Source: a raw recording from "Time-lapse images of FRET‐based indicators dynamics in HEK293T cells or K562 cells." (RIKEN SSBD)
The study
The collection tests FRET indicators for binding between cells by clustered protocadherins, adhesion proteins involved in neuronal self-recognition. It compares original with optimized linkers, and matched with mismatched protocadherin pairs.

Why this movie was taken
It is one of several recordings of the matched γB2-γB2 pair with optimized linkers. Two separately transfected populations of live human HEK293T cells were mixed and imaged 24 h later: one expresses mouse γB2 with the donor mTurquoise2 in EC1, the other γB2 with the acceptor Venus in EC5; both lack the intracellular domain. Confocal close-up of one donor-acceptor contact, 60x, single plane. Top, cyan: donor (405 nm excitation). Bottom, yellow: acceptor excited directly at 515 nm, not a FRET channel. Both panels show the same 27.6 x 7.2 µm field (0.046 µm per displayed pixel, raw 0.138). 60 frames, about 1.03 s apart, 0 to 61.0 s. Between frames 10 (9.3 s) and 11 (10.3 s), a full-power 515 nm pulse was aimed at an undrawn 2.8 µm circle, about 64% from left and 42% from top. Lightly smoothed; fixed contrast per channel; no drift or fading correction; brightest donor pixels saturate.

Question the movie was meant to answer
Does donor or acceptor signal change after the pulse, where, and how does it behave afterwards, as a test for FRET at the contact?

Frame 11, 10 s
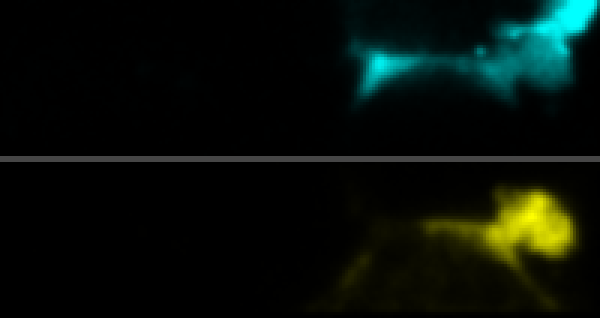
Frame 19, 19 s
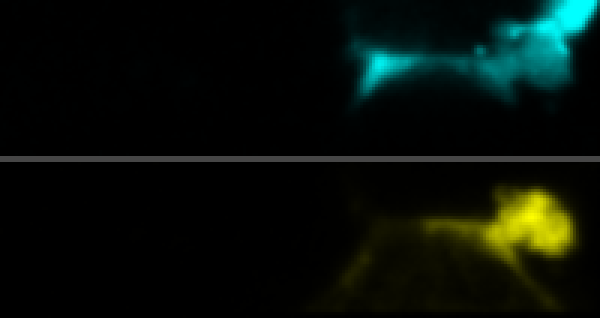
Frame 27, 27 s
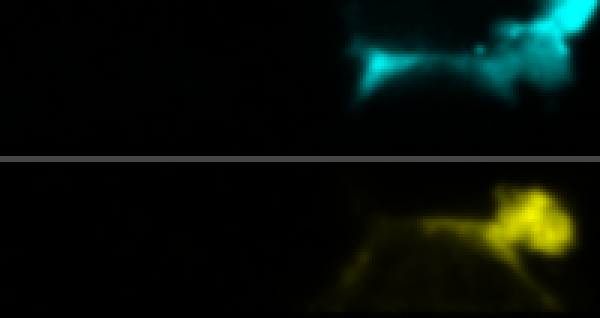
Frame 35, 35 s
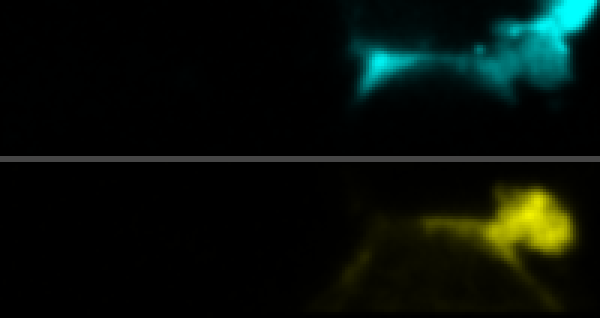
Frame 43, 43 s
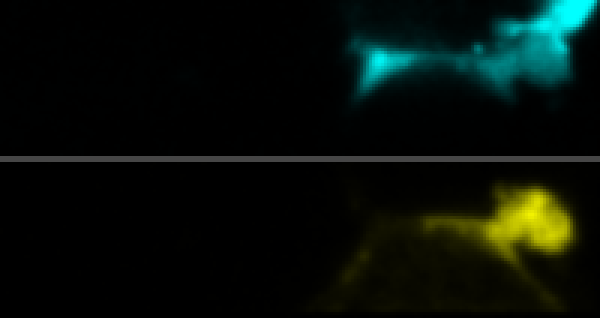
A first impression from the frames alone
ΓB2 without its intracellular domain hardly exchanges along the contact for 51 s. Seen: Venus at the corner falls to about a tenth, creeps to about 13% within roughly 10 s and then stays flat. Its boundary with intact Venus shifts slightly with the membranes but does not visibly widen, and mTurquoise2 at the corner stays bright. Known: LI-cadherin, which lacks cytoskeletal anchoring, moves at about 0.12 µm²/s in HEK293 contacts (cited in the notes), and a protein that mobile would have blurred this edge by micrometres. Inference: because this γB2 lacks the intracellular domain, anchoring through that domain cannot hold it. Trans binding plus cis assembly through the ectodomains may make a nearly solid array, with released molecules rebinding close by. Scanning fade and the limit of resolution keep the diffusion limit rough.

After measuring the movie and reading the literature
Tailless protocadherin hardly moves within cell contacts
In six of six filmed cell contacts, a patch whose fluorescent adhesion protein was bleached stayed dark with a sharp edge for about 50 seconds, so the protein, which lacks its inner part, moved very little; what holds it was not tested.

The tests that would show why the protein is held are missing: no binding mutant, mismatched pair, full-length protein or clean free-membrane bleach was available. What follows is a measured lack of motion in six contacts, with an inferred cause.

Two cells touch, one carrying donor gammaB2 and the other Venus gammaB2, both without the intracellular domain. A pulse bleaches Venus in part of the contact. Freely moving protein would blur the edge of the dark patch within seconds.

That does not happen. Main-corner Venus falls to 8%, rises to about 11% within a few seconds and stays there. Corrected for fading, it gains nothing after frame 14. The early rise may be Venus leaving a reversible dark state, since the unbleached contact dips and partly rebounds in 5 of 6 movies. But the rise is larger nearer the rim in 5 of 6, so a little inflow is possible.

The dark patch keeps a sharp edge in 6 of 6 movies. Late refilling is 2.5% or less in four; two refill by 10-15%, one with interior signal overlapping the contact. Edges are not perfectly still: five of nine widen, including the main one (0.43 to about 0.63 um), and three do not. Apparent D is 0.0034 um2/s or less at all nine. The same fit at 0.01 would at least double eight of nine widths, and LI-cadherin's 0.12 would erase the edges. Smoothing and drift widen edges, so image processing could not have kept them sharp.

Donor brightening lasts in five movies and fades in one, where the contact drifts. In the three movies where donor edges were fitted, three of four did not widen. This suggests little mixing of donor protein, but it is not shown for all six.

Why? Residues 739-940 are deleted, so an anchor through that domain is excluded. Donor-poor Venus next to the main contact refills more than the paired pool, pointing to binding at the contact, although some is probably intracellular. The nearest paper opened, on gammaB4 without its intracellular domain, shows ordered arrays at HEK293 contacts by electron microscopy. A similar array here is plausible and untested. Slow trans binding with rebinding, or generally slow membrane, would look alike.

According to its legend, the source plots Venus over time in Fig. 2d; it uses the bleach only for FRET. Tailless E-cadherin and LI-cadherin behave differently. I found no FRAP of a clustered protocadherin in open literature. What is new is a live mobility limit for one tailless isoform in six HEK293T contacts.

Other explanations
1. Slow trans binding with rebinding or crowding in the narrow cleft, without cis assembly: not excluded, about 30%.

2. Membrane protein generally slow here (temperature unknown, corralling, partners with tails): about 20%. For: the left arm shows little mixing, and a non-adhesive, tailless E-cadherin still has a 31% immobile fraction (PMC4728362). Against: donor-poor regions near the patch refill more than the contact, but part of this signal is intracellular.

3. The pulse cross-links or damages the patch: 5-10%. For: full-power light. Against: intact Venus just outside the patch is not redistributed either. No low-power bleach exists to test it.

4. Reservoir exhausted or contact broken into islands: unlikely. Bright intact contact remains beside all six patches, and a conserved-pool simulation at D=0.12 predicts about 0.31 at the main corner against about 0.12 seen.

5. Scanning fade hides recovery: not in the main movie, where far contact falls 15% and correction leaves no late gain. Far signal falls 24-40% in the others, so their limits are looser.

6. Smoothing, drift, single plane, clipping: Gaussian smoothing and drift widen an edge and cannot keep it sharp. Background is clipped to 0, which may lower the dim residue slightly. The ridge maximum biases dim values upward. Out-of-focus mobile protein is not resolved, and a 51 s excerpt cannot show slower exchange. None of these produces a persistent sharp edge.

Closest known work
Nearest: PMC11830823 (opened in part). GammaB4 lacking its intracellular domain forms ordered zigzag arrays at HEK293 contacts, disrupted by swapping EC5. Same construct logic and a near-identical cell line; another isoform, static electron microscopy, no mobility found by word search. Left as new: a live mobility limit for a tailless clustered protocadherin (gammaB2) in 6 contacts, without proof of mechanism.

PMC8593154 (opened): source; same constructs and bleach; plots Venus over time; no mobility claim.

PMC3478510 (opened in part): LI-cadherin in HEK293 contacts, D 0.124 um2/s, full recovery in minutes. Same kind of bleach, opposite result.

PMC4728362 (opened in part): E-cadherin without its tail loses its specific immobile fraction. Opposite dependence on the tail, different cadherin and cell types.

PMC8901172 (opened by word search): describes the proposed zipper lattice of alternating cis and trans bonds; no live mobility found.

PMC3847041 (opened by word search): N-cadherin cis and trans mutants; no FRAP found.

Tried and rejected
Conserved-pool fit on the uneven pre-pulse profile: best D 0-0.003 at most edges, 0.003-0.005 in Pre_190220_06. One Post_190220_08 edge hardly discriminates below 0.01 and the other is weak; some high-D fits misbehave. I relied on edge widths and the synthetic check, where fitted widths at high D are only lower bounds.

Early rise as dark-state return only: not established. The rise is greater at mid radius than at the centre in 5 of 6 movies (main 0.033 against 0.027; up to 0.062 against 0.024), which allows some inflow from the edge. For dark-state return: the unbleached contact dips 7-13% at the pulse and partly rebounds in 5 of 6 movies; photoswitching is a known FRAP artefact (PMC4169462).

Donor persistence as a six-movie proof: rejected. Donor gain persists in 5 of 6, but in Pre_190222_04 it falls from +21% to +4% by frame 60, where the contact also drifts out of the sampled line. Donor edges were fitted in 3 movies only.

Main left arm as free-membrane control: dim and partly donor-positive, not decisive. The 6-pixel arm sample rises 0.54 to 0.60 raw.

Six searches on protocadherin or cadherin mobility found no FRAP of a clustered protocadherin; only open titles and abstracts are covered.

